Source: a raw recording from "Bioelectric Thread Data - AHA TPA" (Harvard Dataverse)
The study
Bioelectric threads are fibrin threads seeded with human iPSC-derived cardiomyocytes (WTC-GCaMP6f) and 5% cardiac fibroblasts, meant to carry excitation between pieces of heart tissue. The dataset covers electrophysiology and calcium handling under different cell densities, purities and maturation protocols.

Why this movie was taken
It is one of repeated, non-independent trials on one thread, unpaced or paced at 0.5-2 Hz. Culture was RPMI/B27 (inferred from file names). The trigger channel records 15 electrical pulses, the first at 0.30 s, then every 0.556 s (1.8 Hz); a pulse does not imply a response. Pacing site is logged as "top right". Four panels show one field (channels inferred from signals). Top: voltage dye di-4-ANEPPS, raw left, -dF/F (0-2%) right; dominated by motion and vibration, so not a reliable voltage readout. Bottom: GCaMP6f, raw left, dF/F (0-23.1%) right, brighter = higher calcium. Change runs black-purple-orange-pale yellow, against a running baseline (2 s top, 4 s bottom), lightly smoothed, damped in dim areas. There are 409 frames of 20 ms (averaged from 1 ms), 0-8.18 s, the whole recording; 60 µm per camera pixel, enlarged 2x. Motion is uncorrected: edge flicker can be movement, and glow beside tissue scattered light. Use of a contraction blocker is not recorded.

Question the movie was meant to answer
Does calcium in the thread change during 1.8 Hz pacing, and if so where, when, and with what relation to the stimuli?

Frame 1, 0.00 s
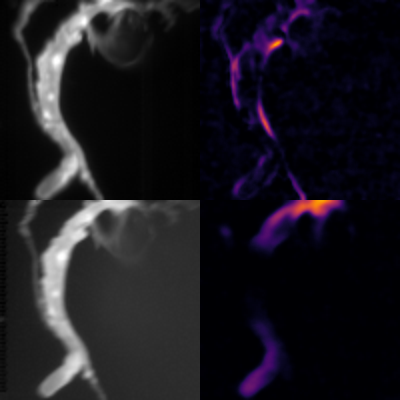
The thread is a fibrin cable populated by human iPSC-derived cardiomyocytes and a few fibroblasts, which here arcs down from the edge of the view, where it runs on out of sight, to a blunt stub, with thinner strands alongside. In coupled cardiomyocytes, an action potential normally passes from cell to cell through gap junctions. It opens L-type channels, and the entering calcium triggers further release from the sarcoplasmic reticulum. SERCA and the sodium-calcium exchanger then clear it, typically over hundreds of milliseconds in iPSC-derived cells. GCaMP6f reports this cycle with a slight lag. Pacing at 1.8 Hz asks whether the cells can fire and recover within 0.556 s, and whether excitation travels the thread's length.

The thread is already active 0.30 s before the first recorded pulse. GCaMP6f shows calcium highest in the upper end of the visible part, nearest the logged pacing site, fading down the upper arc; the middle is near baseline, and the lower bend and stub are weakly raised. The two ends are therefore in different phases. Perhaps a new transient is entering from above while an earlier one decays below, or the ends fire separately; one frame cannot give direction. This activity could be spontaneous or follow earlier, unrecorded stimulation. The voltage panel's thin edge signals look like tissue movement, so I draw no depolarization from them.

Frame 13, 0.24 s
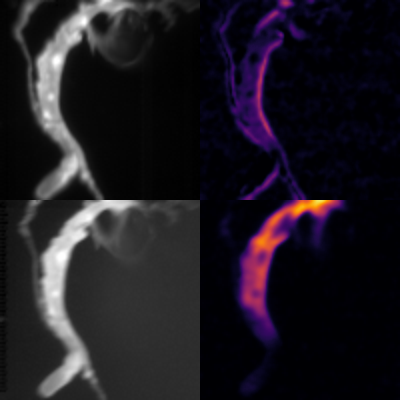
A calcium wave is travelling down the thread from the upper end, which supports the first reading of the opening frame: a new transient entering from above while an older one decays below. GCaMP6f rises in sequence, first along the upper arc, then through the middle, with the leading edge approaching the lower bend by 0.24 s. This order fits action potentials passing cell to cell and triggering calcium release. Taking over 0.2 s to cross the arc, conduction is slow, about a tenth of the roughly 25 cm/s of matured human cardiac patches (PMC5705709), perhaps from sparse coupling or incompletely recovered cells.

Cells behind the front stay raised. The upper end crests at about 0.16-0.22 s, so there removal is just catching up with release, while the middle is still loading. The stub instead falls steadily towards baseline, as expected when SERCA and the exchanger clear calcium. The wave precedes the first recorded pulse, so that pulse cannot have caused it. At 0.30 s the pulse will meet upper cells still rich in calcium, and possibly refractory. The voltage panel's diffuse signal in the middle may include depolarization, but motion could explain it.

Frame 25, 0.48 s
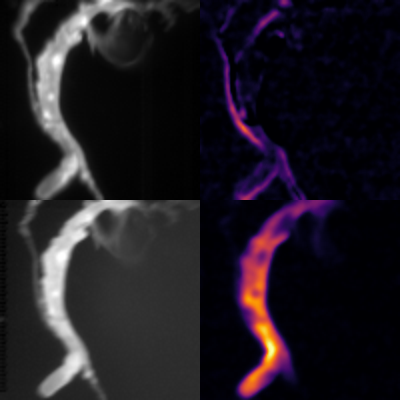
The calcium wave completes its run: it rounds the lower bend and invades the stub, which was near baseline at 0.24 s and is strongly raised by 0.48 s. Cells at the bend now hold the largest relative calcium rise. The front covers the last 3 mm or so in roughly 0.13-0.16 s, about 2 cm/s and close to its speed in the arc, so the bend neither blocks nor noticeably delays excitation.

Recovery follows the same order. The upper end has passed its peak and is falling, while the middle sits near its peak, so removal has overtaken release only where the transient began.

The pulse at 0.30 s evokes no visible new rise near the pacing site by 0.48 s; decay there simply continues. Those cells may be refractory, the pulse may be too weak, or its response may arrive late. The lower thread's rise continues the earlier wave. Shifting edge signals in the voltage panel probably reflect tissue movement, perhaps contraction.

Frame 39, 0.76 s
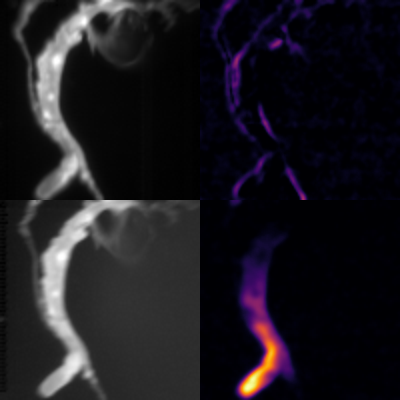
Calcium recovery now sweeps down the thread in the order that excitation did. In the upper end, SERCA and the sodium-calcium exchanger probably outpace release throughout: GCaMP6f falls to about baseline by 0.76 s, and the middle drops from near its peak to a weak residue. The bend crests and begins to decline, while the stub, still climbing at 0.48 s, peaks at roughly 0.66-0.72 s and now holds the thread's largest relative rise. Late activation therefore leaves the far end loaded after the near end has cleared.

No second calcium rise appears near the pacing site in the 0.46 s after the 0.30 s pulse, making a merely late response unlikely. Refractoriness fits, since that pulse met cells in mid-transient, but weak stimulation remains possible. The next pulse, at 0.856 s, should find the upper cells with low calcium and probably more excitable, a useful test between these explanations. The voltage panel's signals remain confined to edges, so they do not settle it.

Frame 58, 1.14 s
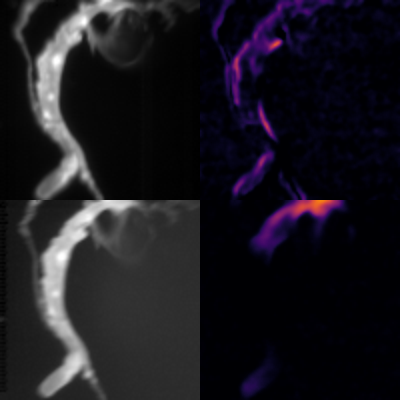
A second calcium wave has started at the thread's upper end, beside the logged pacing site. GCaMP6f there is still at baseline at 0.88 s, is raised by 0.96 s, and the front then runs several millimetres down the upper arc by 1.14 s, again at only a few centimetres per second. The onset falls within about 0.1 s of the 0.856 s pulse, as expected if that pulse captured recovered cells. This favours refractoriness over weak stimulation for the failed 0.30 s pulse, though a spontaneous beat could coincide.

The calcium pattern now closely resembles that at 0.00 s, with the upper end loaded, the middle cleared and the stub holding a residue. The repeat time of about 1.1 s is near two pulse intervals, hinting at 2:1 capture that began before the recording. If so, the 1.412 s pulse should fail.

The stub meanwhile clears most of its calcium, before the new front arrives. A broader voltage-panel signal accompanies the front, but motion could explain it.

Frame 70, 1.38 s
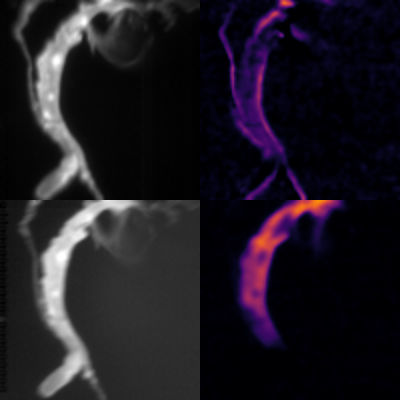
The second calcium wave carries on down the thread without visible block. GCaMP6f rises through the middle, and the front reaches the approach to the lower bend by 1.38 s, covering about 6 mm in 0.24 s (roughly 2.5 cm/s). Cells behind it keep loading, while the upper end levels off near its peak, so removal there has probably caught up with release. The stub clears its residue by about 1.26 s, so the front should meet recovered tissue.

Two small patches in the middle show a weaker relative rise. They match spots of high resting GCaMP6f. The lower one gains about as much absolute signal as its neighbours, so there the weak relative rise mostly reflects a brighter resting signal, perhaps from a dense or autofluorescent clump, rather than cells that fail to release calcium. The upper one is too bright in the raw image to judge. Excitation passes around or through both.

The pattern nearly repeats that of 0.24 s, strengthening the 1.1 s cycle. The 1.412 s pulse should therefore meet calcium-rich upper cells, as the 0.30 s pulse did. Voltage-panel signal also appears along the thin side strand, which shows no calcium rise, suggesting that it is being pulled by contraction.

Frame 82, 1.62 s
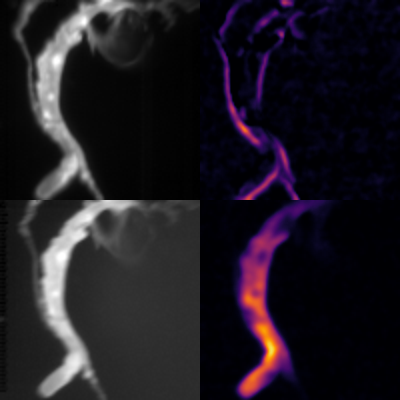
The second calcium wave finishes its run through the thread, again without block. GCaMP6f begins rising at the lower bend by about 1.42 s, the stub starts to load near 1.50 s, and the stub is strongly raised by 1.62 s. The bend reaches the thread's largest relative rise within about 0.2 s, as in the first wave. This repeat suggests a local property, perhaps stronger release or lower background fluorescence.

Meanwhile, calcium in the upper end is already falling by about 1.36 s, before the 1.412 s pulse, and goes on falling without a break; the upper arc follows, while the lower middle stays near its peak. The 1.412 s pulse produces no new rise there by 1.62 s, well past the roughly 0.1 s within which the 0.856 s pulse was followed by a wave. This meets the prediction for 2:1 capture: the upper cells were probably still refractory. A spontaneous rhythm near 1.1 s remains possible.

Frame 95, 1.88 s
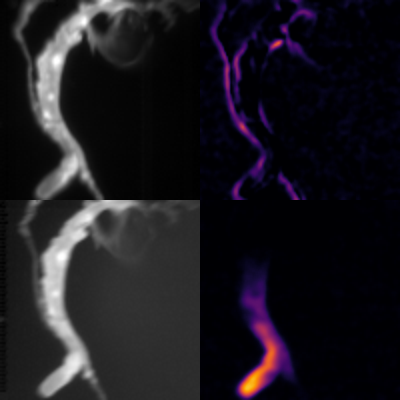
Calcium recovery follows the second wave down the thread, repeating the first cycle. GCaMP6f in the upper end falls to about 15-20% of its rise by 1.76 s and 4-8% by 1.88 s, the upper arc follows, and the middle keeps a weak residue. The bend crests near 1.70 s and then declines, while the stub peaks at about 1.76-1.80 s and now holds the thread's largest relative rise. That peak comes roughly 1.1 s after the stub's previous one, so the far end keeps the same rhythm as the near end.

Upper cells take about 1 s from onset to near-complete clearance, much longer than the 0.556 s pulse interval. If excitability recovers on a similar schedule, every second pulse would fail. The 1.412 s pulse still has no visible response, and the upper cells stay quiet before the 1.968 s pulse.

The voltage-panel signal switches to the opposite edges of the arc and stub, as expected when tissue shifts sideways, probably during relaxation.

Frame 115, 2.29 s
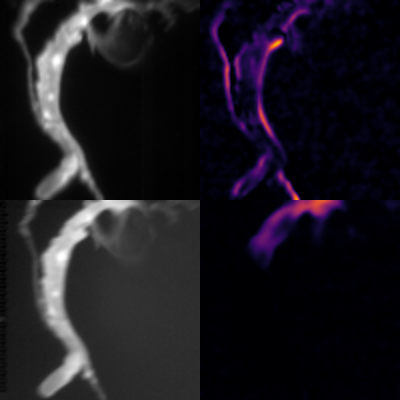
The thread launches a third calcium wave from the upper end, as 2:1 capture predicted. GCaMP6f at the extreme upper end is already turning up by about 2.02 s and is clearly raised by 2.09 s, a delay of roughly 0.06 s after the 1.968 s pulse and the same as after the 0.856 s pulse. The pulse probably reached cells that had regained excitability. A spontaneous beat near 1.1 s could still coincide, but it should drift against the pulses over more cycles unless the periods match closely.

The front runs down the upper arc to its lower part by 2.29 s, again at roughly 2.5 cm/s, while cells behind it keep loading. Meanwhile the bend and then the stub clear most of their calcium, down to roughly a tenth of their rise by 2.29 s, so the wave has recovered tissue ahead. If the pattern holds, the 2.524 s pulse should fail.

The inner-edge voltage signal strengthens by 1.94 s, before both pulse and wave, so it is probably motion. Diffuse signal near the front at 2.29 s remains ambiguous.

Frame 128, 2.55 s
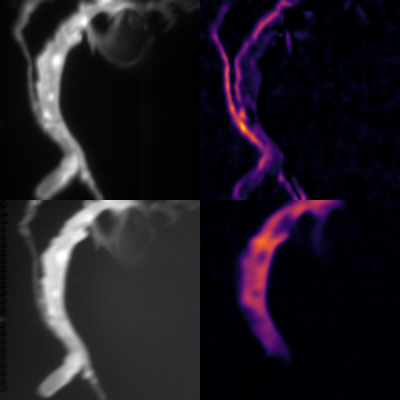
The third calcium wave keeps travelling down the thread without visible block. GCaMP6f rises in turn through the lower arc and the middle, and the front nears the lower bend by 2.55 s. It covers about 6.5 mm in 0.26 s, again roughly 2.5 cm/s, so conduction appears neither to tire nor to speed up over three beats. Cells behind the front keep loading. The upper end, however, flattens from about 2.37 s and then slips slightly, so removal has caught up with release there. The two spots of high resting signal again show a weaker relative rise.

The 2.524 s pulse arrives with the upper cells still calcium-rich, but too late in this interval to judge its effect.

The voltage-panel edge signal switches from the arc's inner to its outer side between 2.41 and 2.51 s, as if the arc were pulled inward, probably by contraction. A fainter signal inside the thread spreads downward in step with, or slightly ahead of, the calcium front; it may include depolarization, but the motion prevents a firm reading.

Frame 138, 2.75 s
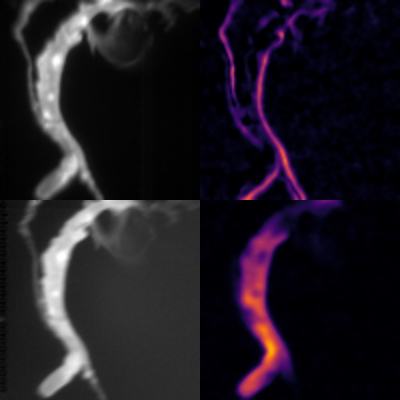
The third calcium wave completes its run, entering the lower bend by 2.59 s and the stub by about 2.65 s. Both are strongly loaded at 2.75 s, with the bend again showing the largest relative rise. All three waves have now crossed the bend at about the speed they had in the arc, so it is no obstacle. Behind the wave calcium falls, and the upper arc has lost about half of its rise.

At the extreme upper end, however, GCaMP6f turns upward at about 2.67 s while the adjoining arc keeps falling. A new beat is probably starting about 0.7 s after the last, contrary to the predicted failure of the 2.524 s pulse, and from cells whose calcium is still about half raised. The delay of about 0.15 s, against less than 0.1 s for the earlier captured beats, could reflect slow activation of partly recovered cells, or a spontaneous beat.

A diffuse voltage-panel signal fills the stub by 2.61 s, before its calcium rises, as depolarization should. Edge signals then switch sides, so motion remains a competing explanation.

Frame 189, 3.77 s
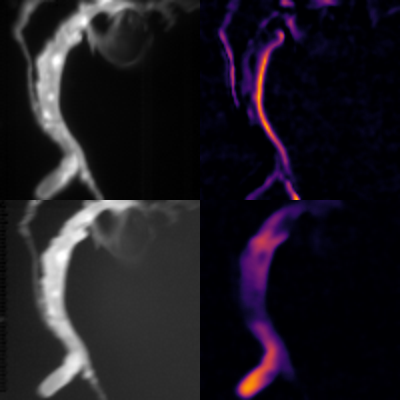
The upper end of the thread leaves its 1.1 s rhythm and begins to fire once per pulse. The rise at 2.75 s becomes a fourth calcium wave: GCaMP6f is strong in the upper end by 2.93 s, in the middle by 3.09 s, at the bend by about 3.28 s and in the stub by about 3.42 s. A fifth starts in the upper end at about 3.23 s, 0.56 s after the fourth, and is in the middle by 3.77 s. Both onsets come about 0.15 s after a pulse (2.524 and 3.08 s). At 3.77 s the extreme upper end is just turning up again, about 0.07 s after the 3.636 s pulse, while the arc below it falls. This fits a switch from 2:1 to 1:1 capture; a fast pacemaker would have to match the pulse interval.

Each wave now follows its predecessor too closely for full recovery. Calcium in the upper end falls only to about half of its rise before the next beat, while the peaks drop by no more than about a tenth; the smaller relative rises therefore mostly report calcium that stays high between beats. Conduction also tires: crossing the upper arc takes about 0.21 s for the third wave, 0.26 s for the fourth and 0.35 s for the fifth. Such progressive delay is Wenckebach-like and fits cells excited before sodium current has recovered.

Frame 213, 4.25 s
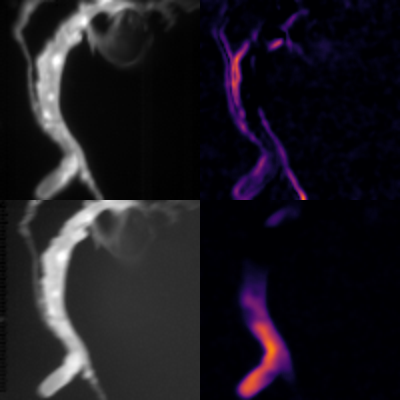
The fifth calcium wave reaches the far end of the thread, while the sixth starts behind it and dies in the upper arc. GCaMP6f carries the fifth through the lower thread to the bend by about 3.96 s, and the stub reloads strongly by 4.25 s.

The sixth activation began at the extreme upper end about 0.07 s after the 3.636 s pulse. It is no weak beat there: calcium climbs back to nearly the fifth wave's peak by about 4.0 s, from a level still half raised, and only looks faint against the raised baseline. It creeps about 4 mm to the upper arc by 4.1-4.2 s and stops just above where the thread widens. Cells below that point fall without any rise in the unnormalised signal, so propagation is blocked, not hidden. After crossing times of 0.21, 0.26 and 0.35 s, this dropped beat completes a Wenckebach sequence, in conduction along the thread rather than in the response to the pulse.

The blocked tissue was probably still refractory from the late fifth wave. The widening may add to this, because a thin source must then charge more tissue; other paced recordings of this thread block at about the same place. The rested tissue below should conduct the next beat better.

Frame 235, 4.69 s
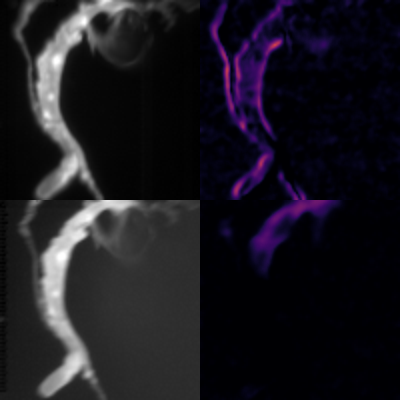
A seventh activation now succeeds where the sixth died. Calcium in the extreme upper end turns up at about 4.27 s, 0.08 s after the 4.192 s pulse and 0.56 s after the previous onset. These cells are therefore probably following every pulse, with a delay like that of the sixth.

The GCaMP6f front runs at a steady 2 cm/s or so from the upper end and is in the middle by 4.69 s. It crosses the upper arc in about 0.25 s, against 0.35 s for the fifth. This supports the prediction that tissue spared by the blocked beat would conduct better: it had about 0.95 s between activations, time to regain excitability and to bring calcium down to about a tenth of its rise. Calcium in the upper end returns to about nine tenths of its first peak, so the modest relative rise there reflects a raised baseline rather than a weak release.

Meanwhile, the bend and then the stub recover. At 4.69 s the bend holds about a sixth of its rise and the stub about a third, both still falling ahead of the front. A diffuse voltage-panel signal inside the arc extends beyond the calcium front, perhaps depolarization leading calcium, but motion could also produce it.

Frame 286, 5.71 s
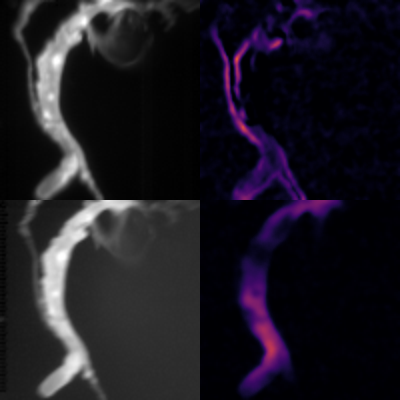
The thread now carries waves so closely spaced that each new one starts before the last has left. The seventh calcium wave runs down the arc at about 2 cm/s, enters the stub by 5.03 s and loads it strongly by 5.21 s. An eighth starts in the upper end at about 4.83 s, crosses the upper arc without block and is entering the stub at 5.71 s. A ninth starts at about 5.37 s and has crossed the upper arc.

GCaMP6f in the upper end turns up 0.07-0.08 s after the 4.748 and 5.304 s pulses, so it probably follows every pulse. There the interval is about 0.55 s, whereas the bend and stub wait 0.7 s between the seventh and eighth waves. The eighth was delayed on the way, taking 0.32 s to cross the upper arc against 0.25 s for the seventh, because it again met incompletely recovered cells.

The ninth trails its predecessor closely. The dark zone between its front and the still-loaded cells below is not cleared tissue: calcium there has fallen only to about half of its rise, and the running baseline hides the rest. Like the sixth, the ninth may slow or block. Diffuse voltage-panel signal again fills the stub as calcium begins to rise, perhaps depolarization, perhaps motion.

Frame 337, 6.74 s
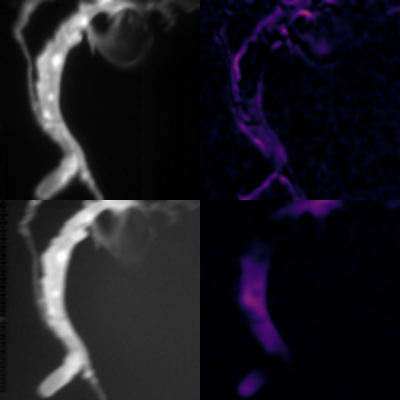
The thread now probably conducts every beat along its whole length. The ninth calcium wave does not block, as I suggested it might: it passes through the middle by 6.05 s and loads the stub by 6.40 s. A tenth begins in the upper end at about 5.93 s and enters the bend by 6.74 s, as an eleventh enters above and the stub's calcium from the ninth declines.

GCaMP6f in the upper end turns up 0.07-0.08 s after the 5.86 and 6.416 s pulses, the same delay as for the three beats before, and repeats every 0.56 s, the pulse interval. This tight locking favours 1:1 capture over an independent pacemaker. The stub follows at about 0.6 s, still settling.

The cost is slower conduction: the ninth and tenth waves take about 0.9 s from upper end to stub, against 0.6 s for the third, as expected in incompletely recovered cells. The upper arc now takes about 0.3 s on every beat, so the delay has stopped growing. Relative rises shrink because calcium no longer clears between beats, while its peaks stay near nine tenths of the first. Diffuse voltage-panel signal travels with each front, perhaps depolarization mixed with motion.

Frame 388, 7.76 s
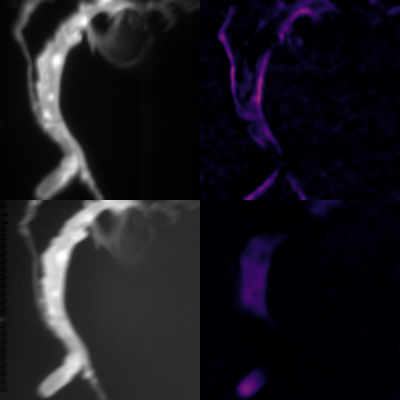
The thread settles into a steady rhythm, conducting two calcium waves at once with partly recovered tissue between them. The tenth wave rounds the bend and loads the stub by 7.08 s; the eleventh follows it there by 7.58 s. A twelfth starts in the upper end at about 7.06 s and is in the lower middle at 7.76 s, when a thirteenth is rising above.

These onsets come 0.07-0.09 s after the 6.972 and 7.528 s pulses, as on every beat since about 3.7 s. The waves also reach each part of the thread at nearly the same delay after each pulse. Such constant phase is strong evidence for 1:1 capture; a pacemaker would need an almost identical period.

Fronts move at roughly 1.4-1.7 cm/s, below the earlier 2.5 cm/s, because cells fire before fully recovering excitability. Calcium no longer returns to rest: everywhere it swings between about 45% and 85-95% of its first full rise. The apparently cleared gaps and faint late waves come largely from a running baseline that has followed this raised minimum. SERCA and the exchanger probably lack the time to finish removal in 0.556 s, so the cells carry more calcium between beats. Alternating voltage-panel edges repeat with each cycle, consistent with contraction.

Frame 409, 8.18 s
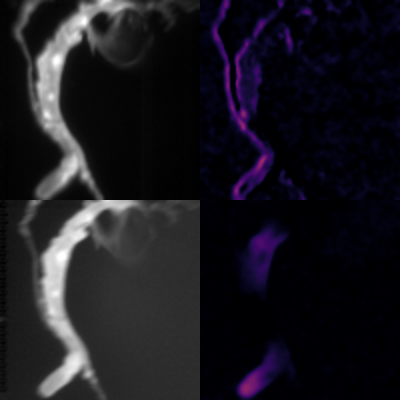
The thread ends the recording still conducting one wave behind another. GCaMP6f carries the twelfth calcium wave through the bend and into the stub from about 7.95 s, while the stub's calcium is still nearly half raised from the eleventh. The thirteenth, which began about 0.07 s after the 7.528 s pulse, descends the arc at roughly 1.5 cm/s and is in the middle by 8.18 s, while the extreme upper end falls to its raised minimum. It looks faint only relative to that minimum. The 8.084 s pulse is too recent to judge.

Diffuse voltage-panel signal fills the stub from about 7.90 s, just before its calcium rises, as depolarization would, though motion remains possible.

Over the recording, calcium waves enter from the pacing side, first once per two pulses, then once per pulse, with one beat lost to conduction block in the upper arc. The fixed delay over the last nine captured pulses makes pacing the likely driver. In an unpaced recording of the same thread, only one beat arises in 8 s, and it starts near the lower bend and spreads both ways, so a fast intrinsic pacemaker at the upper end is unlikely. The waves before the first recorded pulse probably follow earlier, unrecorded stimulation.

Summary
The thread behaves as a chain of coupled cardiomyocytes. Excitation apparently passes from cell to cell, each cell raises calcium, and SERCA and the sodium-calcium exchanger probably clear it. GCaMP6f shows waves entering at the upper edge of the view, near the logged pacing site, and running to the lower stub, with recovery following in the same order. One wave is under way at 0.00 s, before the first recorded pulse. Until about 2.6 s waves repeat every 1.1 s, two pulse intervals, at roughly 2.5 cm/s (taking the panel as the logged 12 mm field). From 2.67 s the upper end fires about every 0.56 s, once per pulse. The next waves cross the upper arc ever more slowly (0.21, 0.26, 0.35 s), and the sixth activation blocks there at about 4.1-4.2 s. The seventh conducts fully, and by about 6-7 s the rhythm is steady, with fronts of about 1.5 cm/s, calcium that stays nearly half raised between beats, and two waves on the thread at once. Of 13 activations, 11 reach the stub, one blocks and one is still travelling at 8.18 s.

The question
Calcium clearly changes, in repeated waves from the upper end through the arc and bend to the stub (compare 1.14, 2.55 and 8.18 s). The upper end is captured 2:1 and then 1:1. The 0.856 and 1.968 s pulses are followed within 0.1 s, whereas the 0.30 and 1.412 s pulses are not. From 2.524 to 7.528 s each pulse is followed by an onset, at about 0.15 s for the first two and a constant 0.07-0.09 s afterwards. Only the response to the 3.636 s pulse fails to cross the thread. Other recordings of this thread support pacing as the cause: at 2 Hz waves come every 1.0 s, locked to alternate pulses; at 1.75 Hz the upper end follows each 0.57 s pulse; and unpaced, a single beat in 8 s starts near the lower bend instead. The wave at 0.00 s precedes the next by two pulse intervals, so stimulation had probably begun before the recording.

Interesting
1. The response doubles its rate while the pulses stay constant. Paced cardiac cells can hold either a 2:1 or a 1:1 rhythm at one rate, depending on history (work cited in PMC5832261), so the upper cells may have slipped from one to the other as action potentials shortened. A repeat at 1.8 Hz makes the same switch later, at about 4.9 s. Confidence is high for the change, low for its cause. Contraction-blocked voltage mapping across the switch could measure action potential duration and refractoriness.

2. The limit on the thread as a conductor is the upper arc. Delay grows beat by beat until one wave blocks, a Wenckebach pattern, and other paced recordings block at about the same place. Incomplete recovery of excitability, perhaps worsened where the thread widens, would explain it. Confidence is high for the pattern, low for the widening. Stepped pacing from both ends would test it: block at a widening should depend on direction.

3. The shrinking relative rises do not mean weak release. Unnormalised GCaMP6f peaks stay at 85-95% of the first, while the minimum between beats climbs to about 45%, and the running baseline follows it. Calcium removal is probably too slow for 0.556 s. Confidence is high for the raised minimum, moderate for the cause. Calibrated calcium imaging, with SERCA or exchanger inhibition, would test it.

